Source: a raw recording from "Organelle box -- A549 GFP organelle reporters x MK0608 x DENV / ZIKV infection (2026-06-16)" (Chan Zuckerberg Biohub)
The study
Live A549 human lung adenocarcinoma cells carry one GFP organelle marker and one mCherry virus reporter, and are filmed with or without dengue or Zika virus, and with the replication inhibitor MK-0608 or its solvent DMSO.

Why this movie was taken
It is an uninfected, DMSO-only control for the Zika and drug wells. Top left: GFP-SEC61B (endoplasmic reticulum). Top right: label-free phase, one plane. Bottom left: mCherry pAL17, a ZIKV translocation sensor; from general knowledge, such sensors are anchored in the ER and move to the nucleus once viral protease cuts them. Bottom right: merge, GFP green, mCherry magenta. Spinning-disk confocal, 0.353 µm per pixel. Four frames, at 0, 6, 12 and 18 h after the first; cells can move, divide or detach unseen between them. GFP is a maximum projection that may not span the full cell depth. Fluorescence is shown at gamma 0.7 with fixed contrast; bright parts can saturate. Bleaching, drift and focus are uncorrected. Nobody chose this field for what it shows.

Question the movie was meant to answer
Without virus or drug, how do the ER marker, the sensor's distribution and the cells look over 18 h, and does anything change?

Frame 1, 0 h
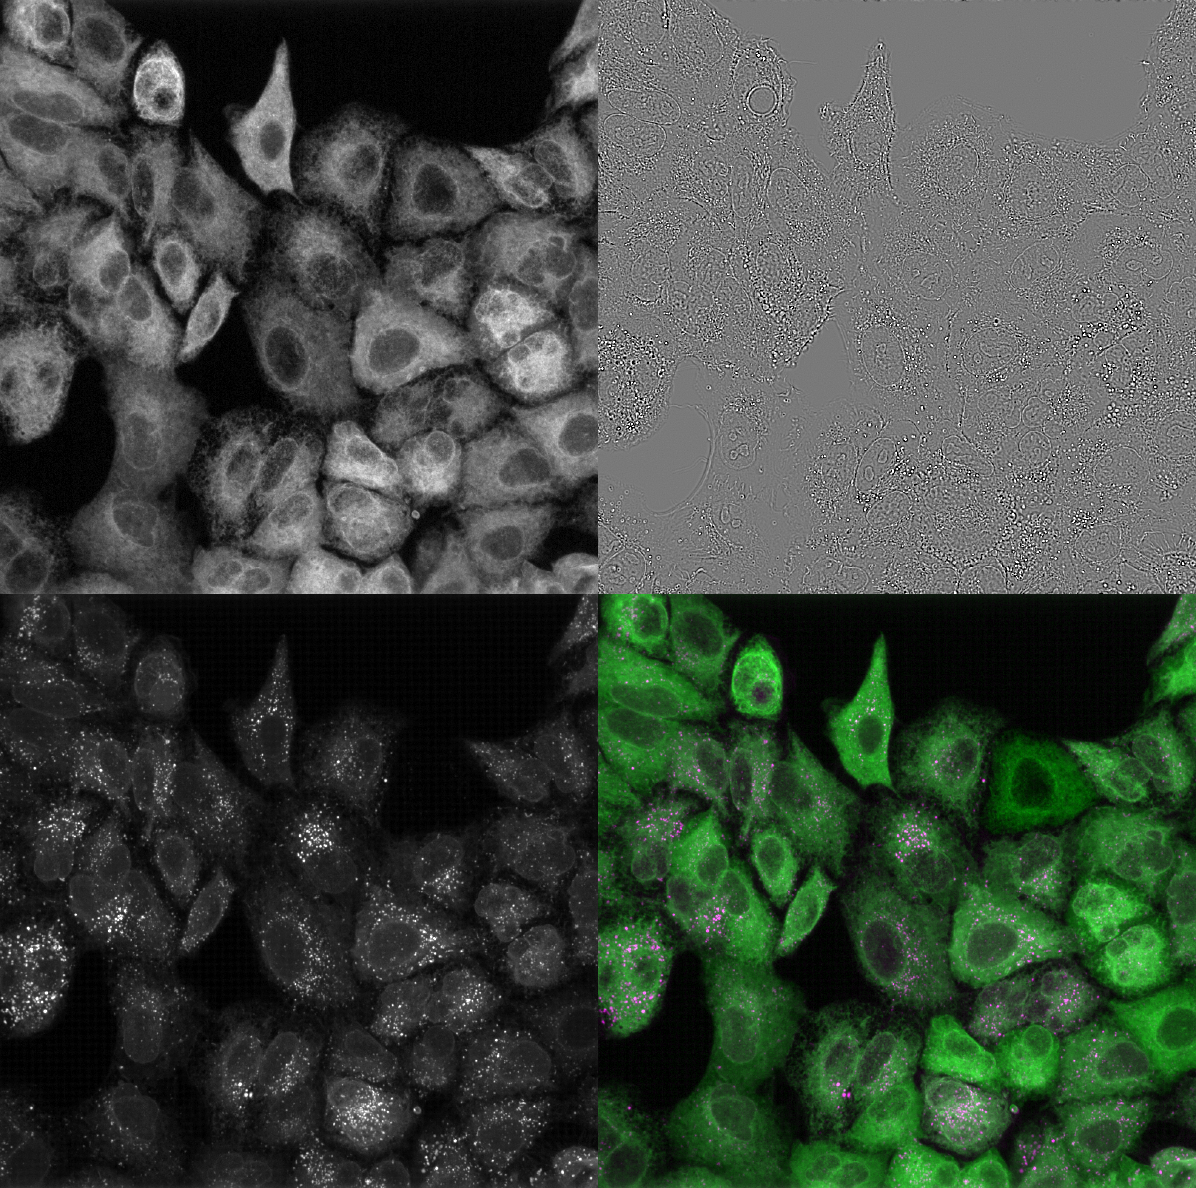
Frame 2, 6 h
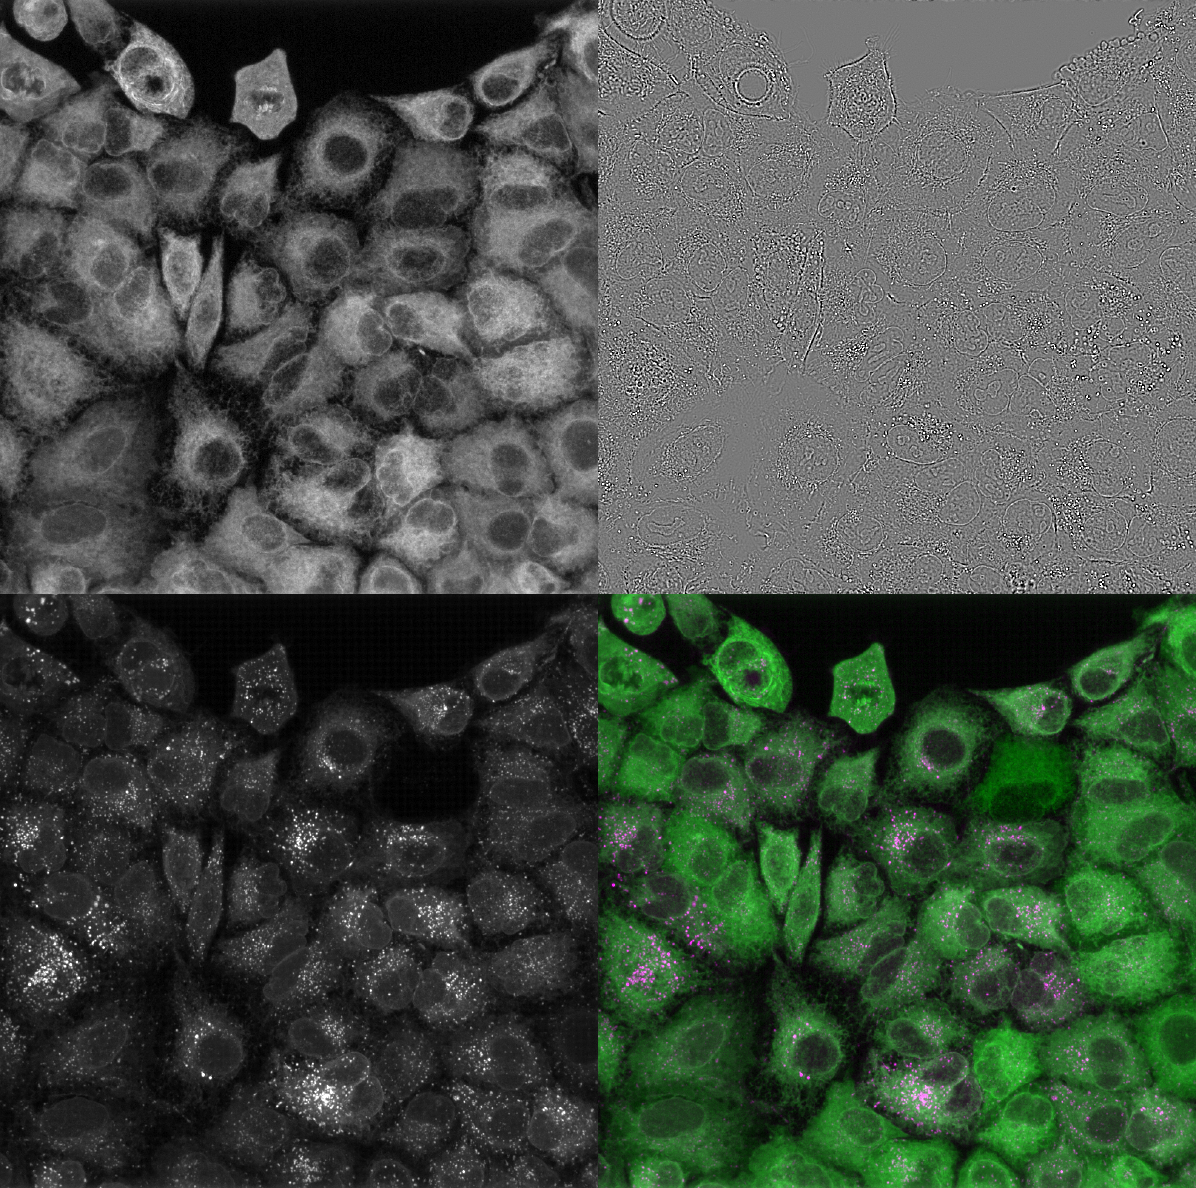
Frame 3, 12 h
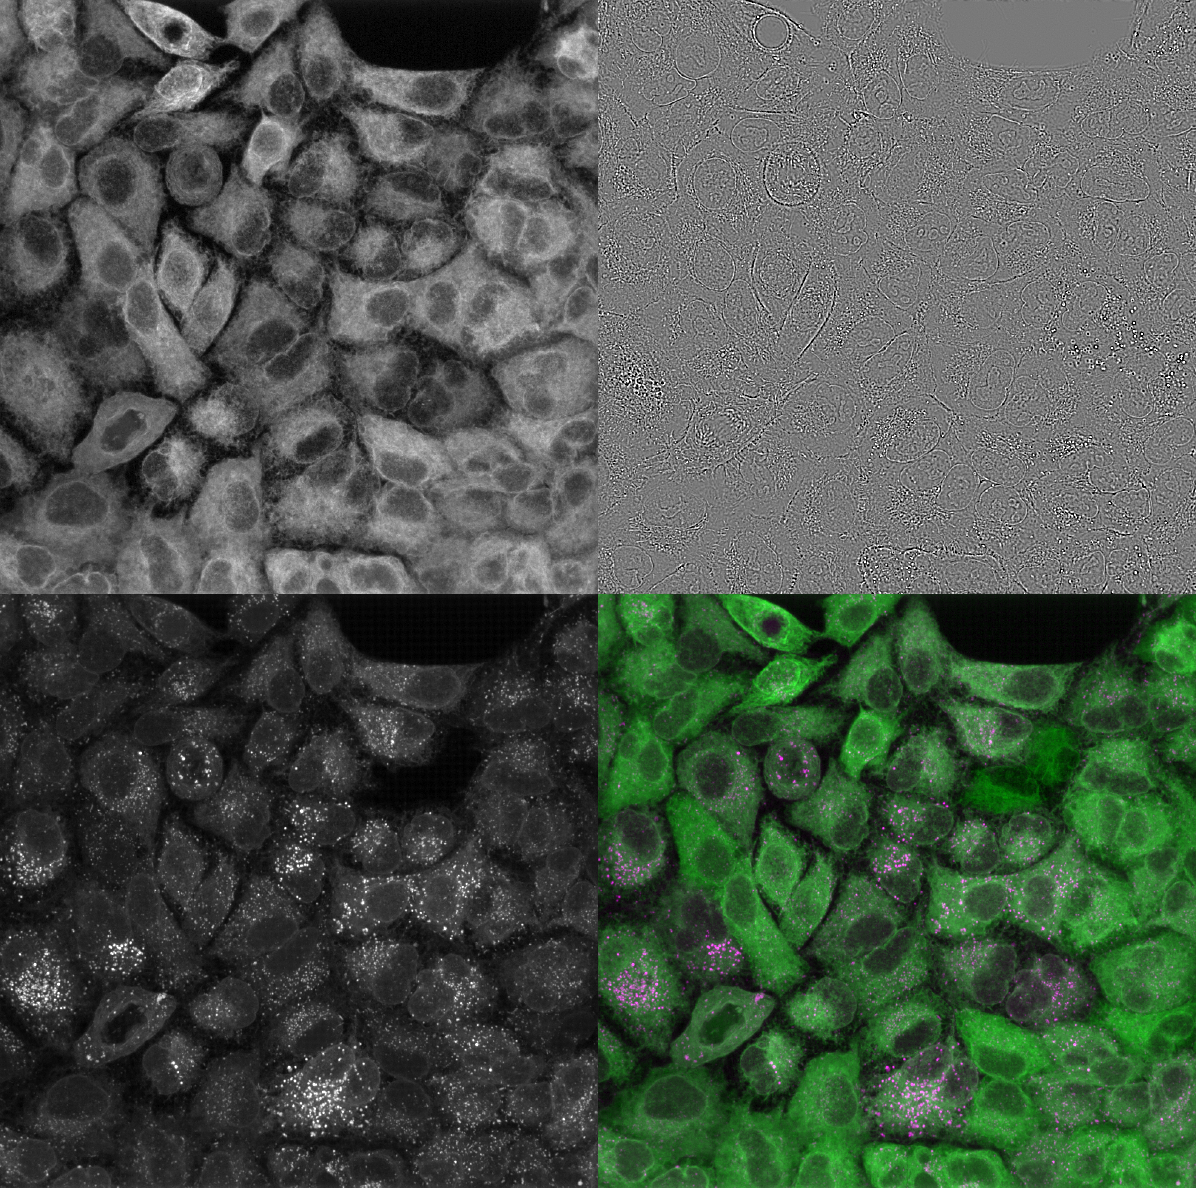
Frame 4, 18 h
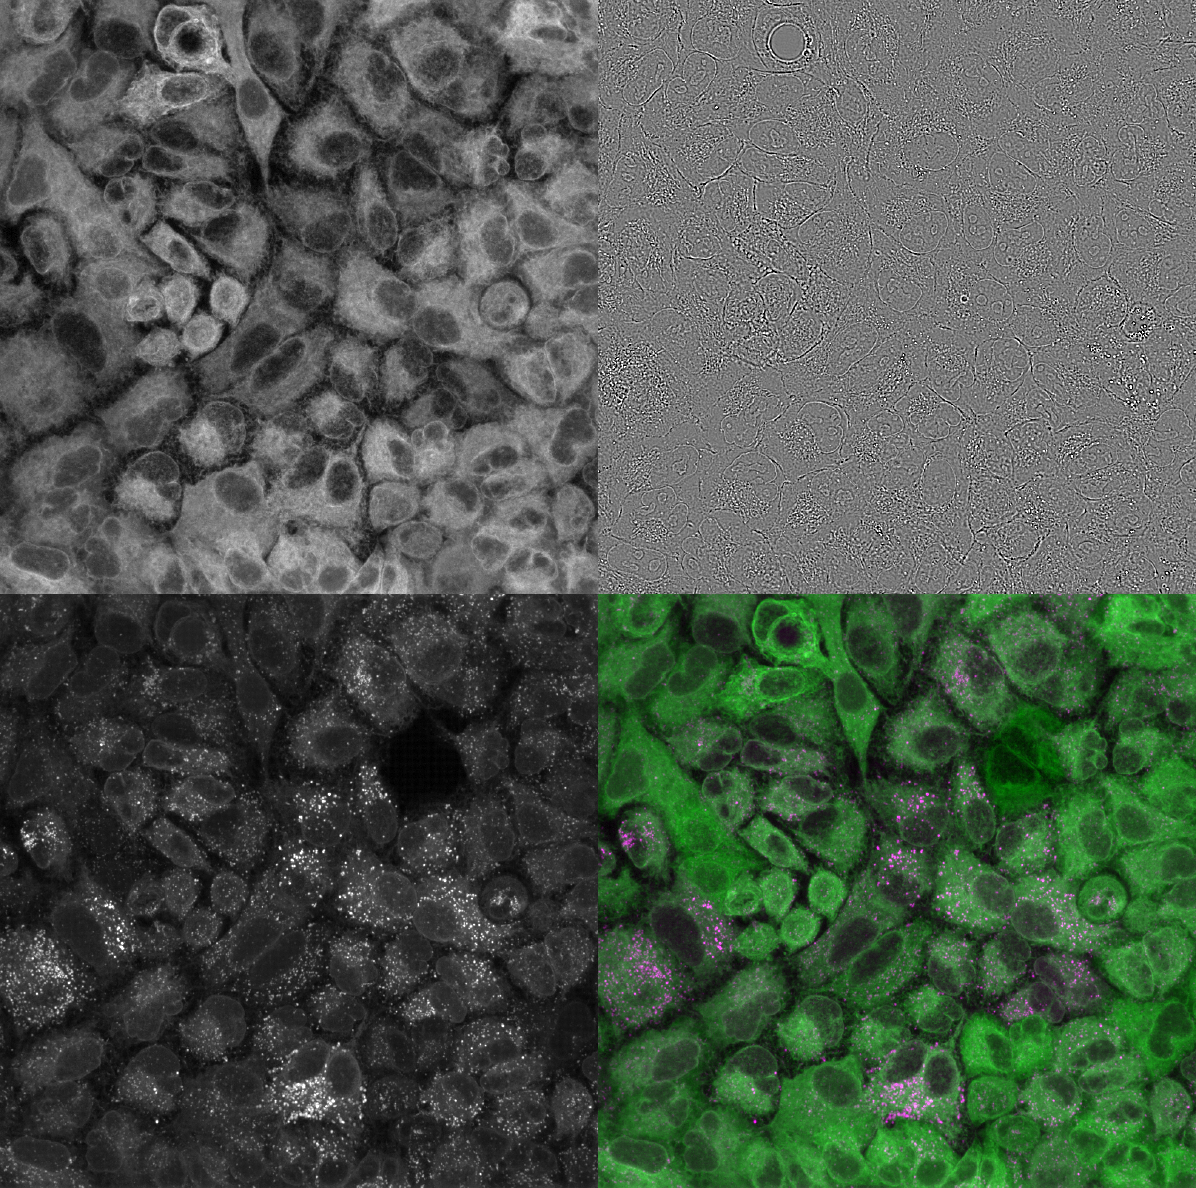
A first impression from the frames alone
A slender pair is replaced by a tight cluster of five unusually small, SEC61B-rich, puncta-poor cells. Seen: two slender cells remain recognizable from 0 to 12 h. At 18 h one slender cell lies beside five small, compact bodies with high SEC61B and few bright sensor puncta; at least some have a nucleus-like interior. Two cells dividing once each cannot give six. Inference: possibilities include multipolar division, closely spaced divisions in a small-cell lineage, recruitment of neighbours, compaction before extrusion, or fragmentation of a dying cell. Multipolar or size-reducing division would be the most unusual.

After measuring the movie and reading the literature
Small-cell cluster probably reflects ordinary cell divisions
A knot of five small cells that replaced a slender pair in one field is probably made of ordinary daughters of two or three neighbouring cells that divided in an unfilmed six-hour gap, although no division was seen.

No division was filmed: 0 of the 6 bodies at issue was seen being born, there is no DNA channel, and this is one event in one movie. What follows about parentage is inference.

What is seen. In this uninfected, solvent-only control two slender, SEC61B-bright A549 cells lie side by side from 0 to 12 h. At 18 h their place holds five compact bodies and a spindle-shaped cell. All channels change together and neighbouring cells persist, so it is not a display fault.

Two descriptions fail. All five bodies are at the 60th-76th percentile of the sheet in sensor puncta, so they are not puncta-poor. Nor are they exceptional in size: round cells of 137-167 µm² occur elsewhere, against 132-148 µm² here by the same outline. Small bright round cells occur by eye in 5 of 5 other movies; a knot of five in 0 of 5.

Explanation. The slender cells grew by about a third before the change, and each body has about half a slender cell's area. That suits ordinary division. Two cells dividing once give four, but a third cell also lay against the pair. At 18 h two nuclei near its old place lie in cytoplasm whose sensor/GFP ratio matches a different neighbour, and measure 79 and 95 µm² against 143 µm² for that neighbour's nucleus at 12 h. The third cell's own ratio reappears in two of the small bodies. Three mothers giving six is thus slightly preferred; two mothers plus two unrelated neighbours remains possible.

What went against it. The raw GFP of four bodies equals that of the pair (0.99), but a control shows this is not an exact balance: two undivided cells in the Zika well gained 31-40% in projected signal just by spreading. Corrected, four bodies carry 1.28-1.38 times the pair, and six carry 1.01-1.08 times the three candidate mothers. The neighbour's nuclear ratio does not match perfectly, nuclear outlines wander between frames, and the spindle cell has no proved source. Whether A's and B's own nuclei halved could not be tested because the outline failed.

Projection could hide overlying cells and 6-h sampling makes any replacement look sudden. Tripolar division is opposed by the budget: six bodies carry 1.52 times the pair, or about 1.9-2.0 times after correction.

The nearest opened paper is PMC6095894, on growth from birth to mitosis; sister timing is in PMC6303304. Nothing new remains beyond one unfilmed example. The record has no paper. Verdict: ordinary divisions about 75%, recruitment about 12%, tripolar about 3%.

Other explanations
1. Recruitment of already small cells: about 12%. For: small round cells in all movies; tissue shifts of tens of pixels; the spindle cell has no identified source. Against: A, B and probably S would have to leave, and halved area would be coincidence.
2. Tripolar division of A and B (3+3): about 3%. For: the count of six. Against: thirds would be about 330 units; bodies have 406-581 before correction. Six carry 1.52 times A+B raw and 1.89-2.01 times after the rounding correction, which moves further from this rival.
3. One slender cell persists as the spindle and the other makes five: under 1%; needs 2.6 times one cell's signal.
4. Fragmentation or apoptosis: under 5% for b1-b4 (smooth, similar size, normal brightness); about 30% that b5 alone is dying. Caspase and DNA not available.
5. Compaction, being high in the sheet, or early extrusion without division: about 5% as the whole explanation; it may coexist, since phase shows curved edges round the cluster. It cannot turn two cells into five, but can make cells look smaller.
6. Projection or excerpting: max projection can hide or overlay cells and makes rounded cells read low, so cells lying above or below at 12 h could have been missed; 6-h sampling produces the appearance of sudden replacement. A splice or display fault is not supported.

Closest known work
PMC6095894 (passages opened), the nearest: single-cell volumes from birth to mitosis in HT29, HeLa, MDCK, Raji, RPE1 and L1210. Same: cells grow, then divide into small newborns. Differs: other lines, true volume, divisions filmed. Nothing is left as new here beyond one unfilmed example in A549.
PMC6303304 (passages opened): leukaemia sister cells have correlated cycle lengths (r = 0.85, mean difference 2.3 h). Same: neighbours or sisters dividing close in time. Differs: not A549; A and B are only presumed sisters.
PMC2289843 (passages opened): multipolar mitoses in WiT49, SW480 and HEK293 (1% in HEK293) with uneven DNA shares; the tripolar rival, no A549 rate.
PMC3382600 (passages opened): confined HeLa give 3-5 daughters, some very unequal; no such confinement here.
PMC2198941 (abstract only): adherent cells lose volume when rounding at mitosis; a caution for size comparison.

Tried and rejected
Compact-blob detector: fired on ordinary cytoplasm (31, 26, 35, 46 hits in the main movie), not used. Registration: low correlations and scattered shifts, so position alone cannot track lineage. Automatic cell outline: poor on pointed, large or crowded cells and ran off target in other3 at 6 h. Automatic nuclear outline: failed visibly on B at 12 h and b2, and caught only part of the spindle cell's nucleus; those three values (191, 99, 40 µm²) are discarded, so halving of A's and B's own nuclei is untested. GFP sum as exact mass balance: rejected after the same-cell control. A filmed mother-to-daughters division for calibration: not identified.

